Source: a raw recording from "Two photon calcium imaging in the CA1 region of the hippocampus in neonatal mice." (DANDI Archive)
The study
The authors image hippocampal area CA1 with a two-photon microscope in unanaesthetised, head-fixed mouse pups 5 to 12 days old, usually recording spontaneous movements too. They ask how the activity of pyramidal cells and inhibitory interneurons relates to the pup's own movements, and whether that changes with age.

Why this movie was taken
It is one recording of many in the collection, not chosen for what it shows, and may be uneventful. GAD-Cre pup 190921_191001, postnatal day 10, lower part of the pyramidal cell layer, spontaneous activity, no stimulus. One grey panel: GCaMP6s, virally expressed in both cell types, brighter when calcium rises. The tdTomato channel marking interneurons is not shown, so the label cannot separate cell types. The clip runs 0 to 59.4 s (169 frames, about 0.35 s apart), from raw frames 92-598 of 12500, three averaged per frame. Pixels are 1 µm (nominal), after 2x enlargement. Recorded movements: complex, 7.8-13.2 s; twitch, 18.6 s. The authors corrected motion, but body movements can still shift the focal plane. Edges trimmed, slight smoothing, fixed contrast, gamma 0.8; no bleaching correction; the picture may be rotated or mirrored.

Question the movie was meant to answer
Which cells change in brightness, when, and does this bear any relation to the recorded movements?

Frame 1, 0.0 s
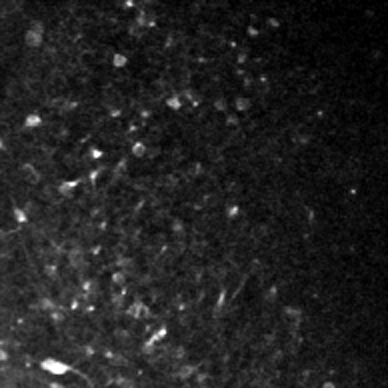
At postnatal day 10, CA1 is a network still being wired. Pyramidal cells excite their targets with glutamate, while GABAergic interneurons, whose axons contact pyramidal somata, dendrites and each other, increasingly restrain them. When a neuron fires, voltage-gated channels, along with NMDA receptors during synaptic input, let calcium in; GCaMP6s binds it and brightens, then fades over a second or more, so bursts register better than single spikes. In newborn rats, sensory feedback from twitches and startles is thought to reach the hippocampus through entorhinal cortex and trigger synchronous CA1 activity, although such events also arise without movement [PMC10217913]; this recording asks whether these cells follow the pup's own movements.

No movement is recorded yet. A scatter of somata and short process segments stands out from dim neuropil, so only a small part of the network is lit; one moment cannot show whether this is resting fluorescence or the tail of recent firing. Several somata are rings, as expected when GCaMP fills the cytoplasm but is excluded from the nucleus. The brightest cell, a spindle-shaped soma with a long process, could be an interneuron, but shape alone cannot settle this. Its brightness, like that of the other bright somata, may reflect strong expression, high resting calcium or recent firing; only change over time can separate these.

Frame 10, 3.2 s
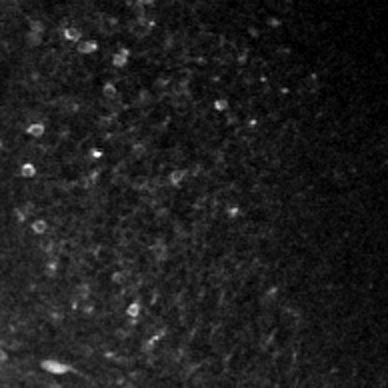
The CA1 network is turning over its active cells without any recorded movement. Many somata and short processes that were bright at the start fade over one to two seconds, as GCaMP6s does when calcium is pumped out after firing, so the first frame probably caught the tail of earlier activity. The spindle-shaped cell dims too, so some of its brightness was probably calcium.

Other cells then switch on in a staggered order. A few neighbouring somata brighten by 2.1 s, more scattered rings by 2.8 s, and several others only at 3.2 s. Each rises within a frame or two, consistent with a brief burst of spikes. Because landmarks such as the compact bright soma stay in place while separate cells rise and fall, a focal shift is unlikely. Most recruits are probably pyramidal cells, given the layer, driven by local or entorhinal input rather than movement feedback.

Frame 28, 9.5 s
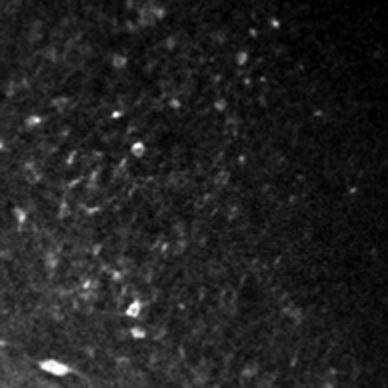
CA1 continues its staggered, cell-by-cell firing until the pup moves, then briefly recruits cells faster. Before 7.8 s, single somata take turns: a triangular one jumps at 5.3 s and fades over about two seconds, and another, with a short process, lights up at 6.7-7.1 s. The compact soma that had served as a landmark also fades, so its brightness was at least partly calcium. A soma just below the triangular one starts to brighten at 7.4 s, before the recorded onset, so movement feedback cannot explain how it began.

At 8.5 s the whole field smears and many rings vanish, as expected when tissue moves during imaging; they return by 8.8 s. Firing then appears in several cells: a round ring soma brightens at 8.8-9.2 s, a soma at 9.2-9.5 s and another on the left at 9.5 s. The second is not the triangular cell but its close neighbour, about 6 µm away, which had fired at 2.8-3.2 s. New onsets are about twice as frequent as before for roughly a second, partly because of recovery from the smear. This is compatible with sensory feedback exciting part of the network, but most somata stay dim, so it is not a population-wide burst.

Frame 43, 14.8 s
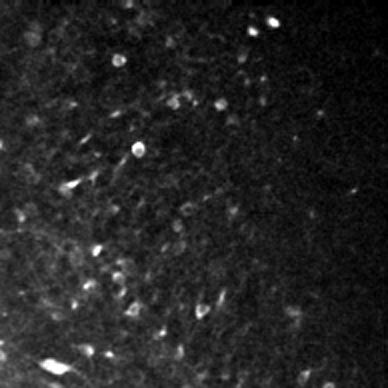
Through the rest of the movement and past its end, CA1 builds up activity as cells that switch on at different times stay bright together, rather than firing in one burst locked to onset. Individual calcium signals grow longer, from about 1.6 s at half height before the movement to two or three seconds here, so the area of bright cells rises by about half between 9.5 and 14.8 s. Longer spike trains would do this, as would slower calcium clearance.

The soma that lit at 9.5 s stays bright until about 14.5 s before dimming, and the round ring soma keeps its high level, while the soma just below the first is almost dark by 11.3 s. A left-side soma fades over about four seconds. An upper soma that was active around 5 s fires again from 10.6-11.0 s, and a second triangular cell appears faintly at 12.0 s and is bright by 13.1 s. An elongated cell also lights up at 12.4-13.1 s, before the movement ends, whereas another ring brightens only at 13.8-14.1 s. These cells hold position in a stable plane, so most changes are probably calcium.

Movement feedback may contribute, but onsets spread over more than four seconds also fit continuing local or entorhinal drive. There is no obvious post-movement silence that would suggest strong network-wide inhibition.

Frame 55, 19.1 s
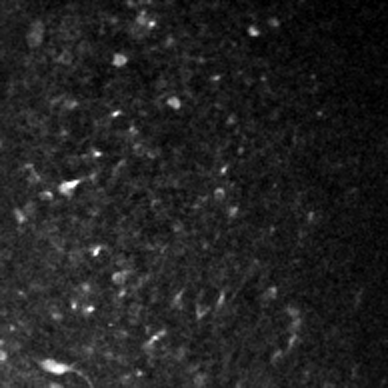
CA1 activity reaches a peak about two and a half seconds after the movement, near 15.6-15.9 s, and then subsides; the twitch at 18.6 s brings no broad burst by 19.1 s. The round ring soma fades from 15.6 s and is nearly gone by 19.1 s, as expected when firing stops and calcium is cleared. Meanwhile, the wedge-shaped soma with a process brightens by 15.6 s and declines only slowly, so it probably fired a longer train. A ring in mid-field peaks near 16.3 s and then fades. One soma beside the wedge-shaped cell jumps at 16.6 s and another brightens weakly at 17.0 s, both before the twitch. Such staggered neighbours suggest local or shared input rather than movement feedback.

After the twitch, the compact soma that fell dark before the movement brightens again by 19.1 s, along with a few small spots and a thin process chain, but new onsets are no more frequent than before and most somata are unchanged or fading. Those spots could be calcium or a slight focal shift. Because GCaMP6s can take several hundred milliseconds to peak, a weak or delayed response remains possible.

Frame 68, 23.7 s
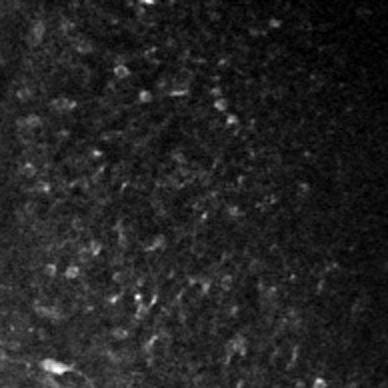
CA1 continues its cell-by-cell turnover at a falling level, and any delayed twitch response looks weak at most. By 19.8 s, about 1.2 s after the twitch, only a few somata have brightened: a triangular cell, the compact soma, which was already rising at 19.1 s, and one in the upper middle. Twitch feedback could have driven these few, but a similar number switch on when the pup is still.

The wedge-shaped soma meanwhile fades within about two seconds, so its train has ended. Later recruits are too staggered for one shared trigger: a row of rings and a lower ring at 21.2 s, then an upper ring that brightens at 20.5-20.9 s, sags, and jumps again at 22.3 s, probably through two bursts. This ring was also active near 5 s and again at 10.6-14.5 s, so the same neuron can rejoin after several seconds. As it fades, its neighbour brightens by 23.7 s, which could reflect local coupling or chance.

The spindle-shaped cell stays bright throughout, from sustained firing or high resting fluorescence. It also holds position, although some fine segments at 23.7 s could reflect a slight focal shift.

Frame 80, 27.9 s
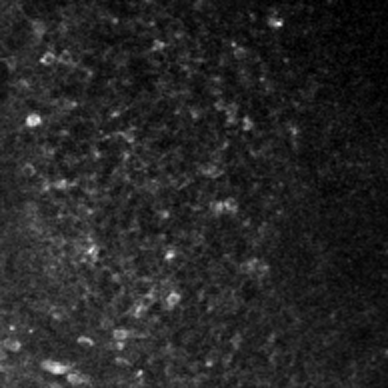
CA1 recruits a looser, more synchronous group of cells while the pup is still. By 24.4 s, about eight scattered somata have brightened within roughly 0.7 s, while the spindle-shaped cell and its process hold position, so most of these are probably real calcium rises. With no recorded movement, shared entorhinal or local excitatory drive is the likelier source.

The cells then diverge: one ring is nearly dim by 25.1 s, whereas a double-lobed soma stays bright to 25.8 s before declining. A larger soma near it builds to a peak around 25.8-26.5 s, and a mid-field soma also peaks near 25.8 s, suggesting longer or later spike trains. Fewer cells are active at 26.5-27.2 s.

Several somata appear together at 27.9 s, including a round one and a lower ring. This could be a second group, but the spindle-shaped cell dims, its process disappears and a soma appears beside it, so a focal shift probably contributes.

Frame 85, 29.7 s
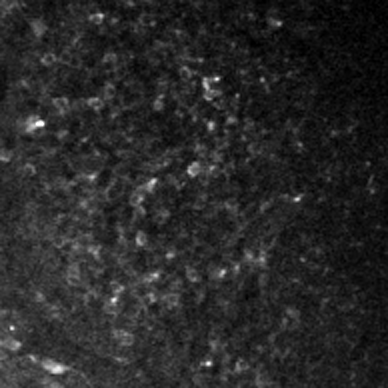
CA1 passes activity on to new cells while the pup is still. The group bright at 27.9 s winds down unevenly: the lower ring is faint by 29.0 s, whereas the round soma holds to 28.6 s and then fades. This stepwise decay fits calcium clearance, so that group was probably more genuine firing than I allowed.

Its replacements come in sequence. The compact mid-field soma peaks at 28.3-28.6 s and declines, a ring near it builds from 28.6 to 29.0 s, and another ring with an elongated neighbour is bright by 29.3 s. A clustered group of cells and a spot beside the fading round soma brighten at 29.3-29.7 s. Such spread timing, over more than a second, suggests drifting local or entorhinal drive rather than one shared trigger.

The spindle-shaped cell's process also returns as the soma beside it vanishes. The focal plane may therefore be drifting back, and some of the fine processes now visible may not reflect firing.

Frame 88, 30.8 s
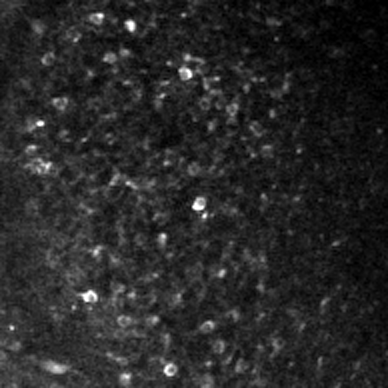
CA1 recruits another loose group of cells, some strongly, with no recorded movement. A triangular soma in the lower field brightens at 30.1 s and is already fading when its neighbour, a ring with a short process, jumps from near invisibility to very bright by 30.4 s. A ring low in the field switches on in the same step, while an upper ring builds from 30.1 to 30.8 s. A mid-field ring and a compact upper soma then appear abruptly at 30.8 s, with several fainter lower rings. The sharpest rises probably reflect bursts of spikes, and the slower build-up several spikes in succession.

The earlier ring and clustered cells fade in place, supporting calcium clearance. The spindle-shaped cell also holds position but dims, so some faint newcomers could still reflect a small focal shift. Shared entorhinal or local drive could loosely align these cells, since the onsets spread over about 0.7 s and most somata stay dim.

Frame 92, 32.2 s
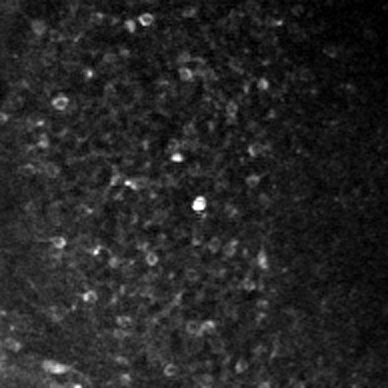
CA1 lets most of the last group fall silent and passes activity to new cells one by one, still with no recorded movement. The ring with a short process, the low ring and the two bright upper cells fade in place over about a second, as expected when firing stops and calcium is cleared. The mid-field ring instead stays bright and is brightest at 32.2 s, so it probably keeps firing; its centre now looks filled, perhaps because the display is near saturation.

Replacements start at different times. A small soma on the left peaks at 31.1 s and fades, an upper-left ring peaks at 31.5 s, and an upper ring and compact mid-field soma, first visible at 31.5 s, are bright by 31.8 s. Two more rings stand out at 32.2 s. The spindle-shaped cell holds position, favouring calcium over focal drift. These scattered onsets fit uneven local or entorhinal drive better than one shared trigger.

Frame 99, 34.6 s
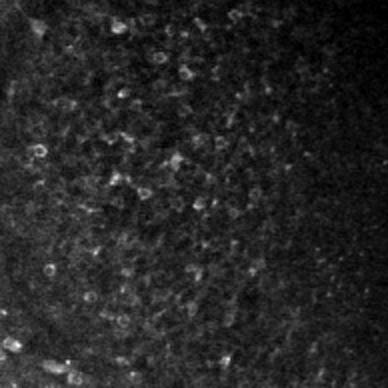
CA1 hands activity on again, with no recorded movement, but part of the turnover is probably a change in focal plane. The mid-field ring, which I described as still firing, has passed its peak: it holds to 32.5 s, then fades steadily until only a crescent remains at 34.6 s, as expected once spiking stops and calcium is cleared. The upper-left and upper rings fade too.

New cells join at different times. An upper soma builds from 32.9 s and stays bright, probably firing repeatedly; one clustered cell brightens at 33.2 s as its neighbour dims. A left ring is bright by 33.9 s and declines, and two more rings appear only at 34.6 s. This spread fits uneven local or entorhinal drive.

Around 33.9 s, however, a broader soma emerges almost where the compact mid-field cell faded, and a process-bearing upper-left soma becomes clearer. By 34.6 s the spindle-shaped cell has lost its process and gained a neighbouring soma, as at 27.9 s, so some newcomers may simply have entered focus.

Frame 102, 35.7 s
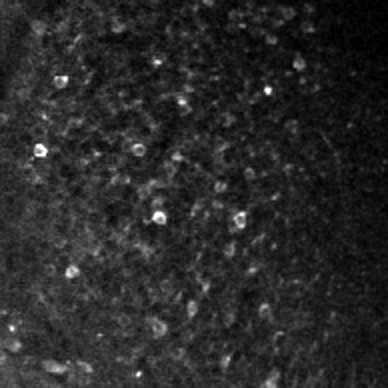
CA1 recruits another loosely synchronous group of cells with no recorded movement, and several respond strongly. A left ring already visible at 34.6 s jumps to near display saturation by 35.0 s without moving, which points to a burst of spikes. An upper-left ring and a mid-field ring appear in the same step. The mid-field ring's neighbour, a lower-left soma and a compact upper soma are faint at 35.0 s and bright by 35.4 s, while another ring joins only at 35.7 s. The early members stay bright, through continued firing or because GCaMP6s decays slowly.

The upper soma that was probably firing repeatedly now fades, as do the clustered cells and an older left ring. Onsets within about 0.7 s suggest shared entorhinal or local drive, probably with recurrent excitation.

Some turnover is probably focal: the broad mid-field soma breaks up, a thin process appears, and the soma beside the spindle-shaped cell gives way to an elongated one. The strongest risers hold position, so they are most likely real calcium signals.

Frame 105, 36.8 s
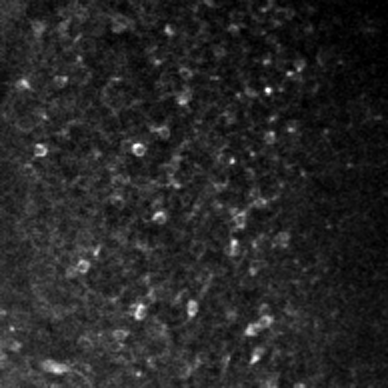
CA1 lets most of the last group fall silent as other cells take over, with no movement recorded, but a change in focal plane probably exaggerates the handover. The left ring, upper-left ring, mid-field ring and its neighbour dim in place, as expected when spiking stops and calcium is cleared. The ring that joined last, at 35.7 s, instead keeps brightening to 36.4 s, most likely from continued firing; it lies where the round ring soma glowed during the movement, so the same neuron has probably rejoined after some sixteen seconds.

Lower in the field, several somata become bright together at 36.4 s: a ring, a touching pair and a small cell below the pair. An elongated soma and a compact one, both already visible, brighten in the same step, and two more somata appear farther up by 36.8 s. One member of the pair was faint at 36.1 s, so its rise could be a burst driven by shared local or entorhinal input.

However, the lower-left soma gives way to an adjacent ring, and the spindle-shaped cell regains its process as its neighbour fades. These side-by-side swaps suggest focal drift, so the lower group may not be purely synchronous firing.

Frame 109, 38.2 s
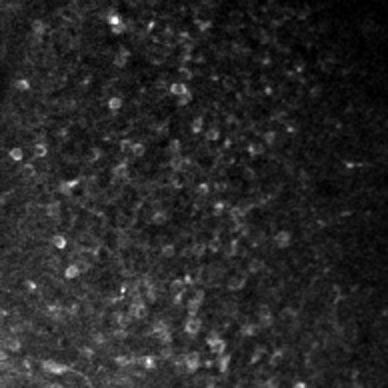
CA1 passes activity from the group that brightened at 36.4 s to a staggered set of new cells, still with no recorded movement. The lower ring, elongated soma and touching pair fade in place, as does the mid-field ring, consistent with calcium clearance once firing stops. By 37.1 s, adjacent somata have lit up beside the lower ring and beneath the elongated cell, while a compact upper soma and an angular left-side cell brighten abruptly, probably with spike bursts.

A ring below the angular cell rises from faint to bright by 37.5 s and declines after 37.8 s. Others, including a far-left ring, strengthen only at 37.8-38.2 s. Local excitation could recruit neighbours, but these spread onsets do not require it.

The spindle-shaped cell keeps its position and process. The lower-left soma also brightens again as its touching ring fades; because both were visible together, their earlier swap was more likely alternating activity than the focal drift I suggested. The blurred lower cells at 38.2 s remain ambiguous.

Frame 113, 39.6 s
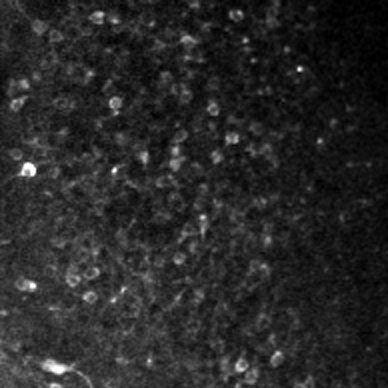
CA1 continues its staggered handover with no recorded movement, and some cells now fire for longer. A far-left ring builds from faint at 38.2 s to near display saturation at 39.6 s without moving, probably because a spike train adds calcium faster than the cell can clear it. The rings just above it fade.

Onsets elsewhere are spread out: a mid-field ring and a lower cell brighten at 38.5 s, that cell's neighbour at 38.9 s and a left-side ring at 39.2 s, while several upper rings stand out only at 39.6 s. One of these peaked near 37.8 s, faded to about a third by 39.2 s and is bright again at 39.6 s in the same place, so the same cell probably fired twice within about two seconds. In a touching left-side pair, both are visible at 38.5 s before the upper fades, again favouring alternating activity.

The spindle-shaped cell and its process brighten together in a step between 38.2 and 38.9 s and then stay near saturation, from renewed firing or sharper focus. The blurred lower cells fade largely together, so a slight focal change may contribute.

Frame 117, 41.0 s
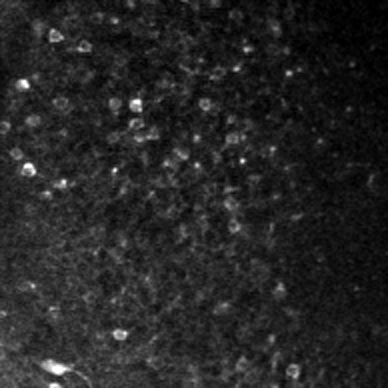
CA1 shifts its activity toward one side of the field, with cells joining over about a second and still no recorded movement. By 40.0 s a triangular cell with a process has jumped from faint to very bright and a left soma has brightened strongly, probably through spike bursts. Its neighbouring ring, two cells below the far-left ring and a low oval soma are bright by 40.3 s. The far-left ring holds to 40.0 s, then dims slowly until its dark nucleus shows clearly again, as expected when its spike train ends and calcium is cleared.

A compact soma near saturates at 40.3 s as the ring beside it fades. One cell below it lights up in the same step, and another, between the two, follows at 41.0 s. With only one clear delay, shared input explains this as well as recurrent excitation does, and chance also remains possible in tissue this active.

The spindle-shaped cell keeps its position and process, arguing against a large focal shift, though the lower rings fade almost together.

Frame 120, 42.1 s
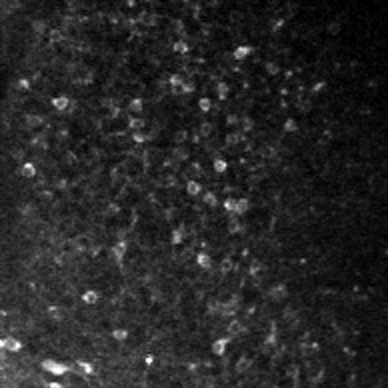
CA1 moves its activity from the left side of the field toward the middle, recruiting cells stepwise with no recorded movement. The triangular cell, its neighbouring ring and the left soma fade in place, and the low oval soma more slowly, as expected when firing stops and calcium is cleared. The compact soma and the ring below it dim after 41.4 s.

An upper ring and a lower-left ring switch on by 41.4 s, and another left ring by 41.7 s. In mid-field, one soma builds up over 41.4-41.7 s, then its touching neighbour and two nearby rings stand out at 42.1 s. This clustering could reflect recurrent excitation or shared input.

A soma also lights up beside the spindle-shaped cell, but the spindle-shaped cell's process stays visible and in place alongside it, so the plane there has moved little and this neighbour probably fired. A compact low spot brightens stepwise from 41.7 s, which also fits calcium. The edge cell and the process-bearing cell that emerge low in the field at 42.1 s are less certain; a slight focal change could have helped reveal them.

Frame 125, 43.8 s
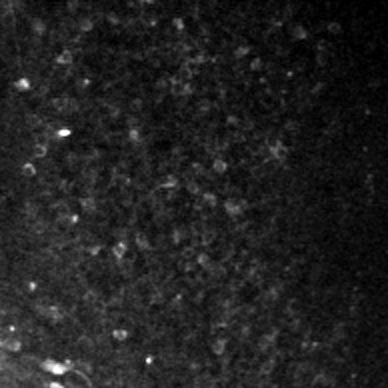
CA1 lets its mid-field group fall silent without recruiting a comparable group, and the area of bright cells roughly halves by 43.8 s; no movement is recorded. The touching pair and nearby rings fade in place over about 1.5 s, as expected when spiking stops and calcium is cleared. One of those rings brightens further to 42.4-42.8 s before declining, and a process-bearing cell below them jumps at 42.4 s and then dims, so the group did not fire as one.

Replacements are few and staggered. The left soma that was bright at 40.0 s jumps again at 42.4 s after a partial fade, so it probably fired a second train, and an upper-left ring appears at 43.1 s. A compact oval cell climbs from faint at 43.1 s to near display saturation at 43.8 s, probably through a spike train, and a small soma below it lights up only at 43.8 s.

The spindle-shaped cell keeps its process while the neighbouring soma fades, and the compact low spot persists, so the plane is fairly steady and the quieting is probably real.

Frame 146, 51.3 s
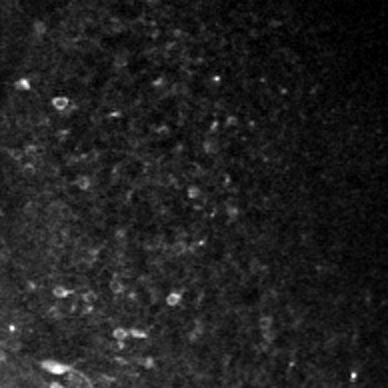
CA1 passes through a lull and then recruits cells again in turn, with no recorded movement. By 45.3-46.0 s most somata have dimmed while the spindle-shaped cell keeps its process, so the network really is quieter. The compact oval cell fades over several seconds, as calcium is cleared after its train.

By 46.3 s two upper cells and a mid-field soma are bright; the mid-field soma fades and brightens again at 48.1-48.8 s, so it fired at least twice. A lower ring brightens by 47.4 s, dims by 48.8 s and brightens again by 49.9 s, and the left soma of 42.4 s, dark since about 46 s, returns at 49.9 s and peaks at 50.9 s. The same neurons can therefore rejoin within seconds, probably under recurring local or entorhinal drive. By 51.3 s a lower cluster includes an elongated cell beside that ring.

The spindle-shaped cell dims through 46-49 s, with its process thin but still visible. At 50.2-50.9 s another soma lights up against that process, so a brief focal change may add to the late recruits, but an upper-left ring that holds position from 50.2 s favours calcium.

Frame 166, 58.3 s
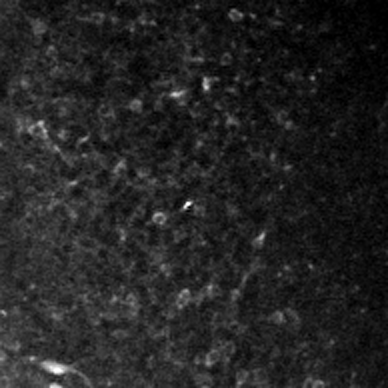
CA1 enters a second, deeper lull and then recruits a small new group, with no recorded movement. The cells bright at 51.3 s, including the lower ring and its elongated neighbour, fade in place, and by 53.7 s the area of bright cells is the smallest so far. The spindle-shaped cell keeps its position and process, so this is a real quieting. The lull is incomplete: one upper soma stays bright, while a small spot near it nearly saturates at 54.8 s and another soma brightens at 55.2 s, probably from spike bursts.

The upper-left ring brightens again at 56.2 s, followed at 56.6-56.9 s by a triangular soma, an elongated cell and then several lower rings. Shared entorhinal or local drive returning after the lull could explain this. These cells fade from about 57.3 s at an ordinary rate for calcium clearance.

At 58.3 s the whole field brightens and a different set of rings, a soma with a long process and other process segments appear together. So many new structures in one step, the neuropil included, suggest a focal shift, perhaps from an unrecorded body movement, although a real burst of firing could be mixed in.

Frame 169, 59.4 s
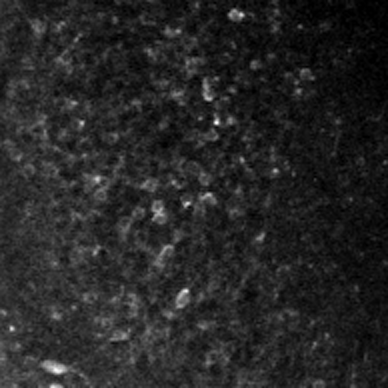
CA1 ends the clip still changing its active cells, with no recorded movement, but much of this last change is probably a gradual drift in focal plane. Several structures change shape rather than just brightness: the bright mid-field streak becomes the edge of a ring, an upper soma extends downward, and the long processes and left process-bearing soma fade as small rings appear. This strengthens the focal explanation for the abrupt change at 58.3 s.

Some firing is still likely. A mid-field ring peaks at 58.7 s and then dims as a touching ring appears above it by 59.4 s, while a lower ring brightens in place, probably from repeated spikes. The spindle-shaped cell stays put, with its process a little fainter.

Across the minute, small groups fire in staggered turns, and the busiest stretch, from about 24 to 43 s, has no recorded movement. During the long movement, cells stay bright longer and activity builds up to a peak after it ends; feedback may have contributed, but one movement and one twitch cannot establish a link, and local or entorhinal drive probably explains most activity.

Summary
At postnatal day 10, CA1 pyramidal cells and interneurons fire when excitation outweighs inhibition. Spikes admit calcium, which brightens GCaMP6s quickly and is then cleared over a second or more. Throughout this minute, different small sets of somata took turns, while most cells stayed dim.

Turnover was already under way before the movement (0-7.8 s). From 8.8 s new cells lit up somewhat faster, and signals then lasted longer (two to three seconds at half height, against about 1.6 s before), so bright cells accumulated to a peak at 15.6-15.9 s, after the movement ended. Few cells brightened after the 18.6 s twitch. The busiest stretch, 24-43 s, had no recorded movement: looser groups formed within about 0.7 s (24.4, 30.1-30.8 and 35.0-35.7 s), and activity then shifted to the left of the field and mid-field (40.0-42.1 s). Lulls near 46 and 54 s were followed by renewed recruitment.

Shared entorhinal or local drive probably dominates. Focal shifts complicate several handovers, especially around 8.5, 27.9, 34.6 and 58.3-59.4 s.

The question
Partly answered. Many scattered somata change brightness throughout the clip, with the clearest rises holding position: the left ring at 35.0 s, the far-left ring at 39.6 s and the compact soma at 40.3 s. The relation to movement remains unresolved. About twice as many cells per frame switched on at 8.8-9.5 s as just before, though partly because the field was recovering from a motion smear, and a soma near the first responders had begun to brighten at 7.4 s, before the recorded onset. New onsets after the twitch were no more frequent than usual. On average about half as many sites again were active at 24-44 s, without recorded movement, as during the movement, though a less stable focal plane may inflate that figure. One movement and one twitch, focal shifts and unidentified cell types prevent a firm conclusion.

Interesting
1. Calcium signals lengthened from mid-movement to about 21 s, then shortened again. Movement feedback could prolong firing, or clearance could slow; a steadier focal plane may also contribute. A clip from another 10-day-old pup shows similar lengthening with no running recorded, so confidence in a movement link is low. Comparing signal durations around every movement in the 12,500 frames would test it.

2. Some neurons rejoined after silence: the left soma was bright at 40.0 and 42.4 s, dark for several seconds, then bright at 50.9 s; an upper soma was active near 5, 11, 22, 46 and 55 s. Recurring membership could mean early assemblies. Confidence is high for reactivation and low for assemblies. Clustering co-active cells across the full recording, after excluding focal shifts, would test this.

3. The spindle-shaped cell stayed bright longer than almost any other, though it dimmed at 30-38 and 46-49 s and was near display saturation for much of the rest. It could be a tonically active interneuron or a strongly expressing cell with high resting calcium. Confidence is low. The tdTomato channel would show whether it is GABAergic, and targeted electrical recording whether it fires steadily.

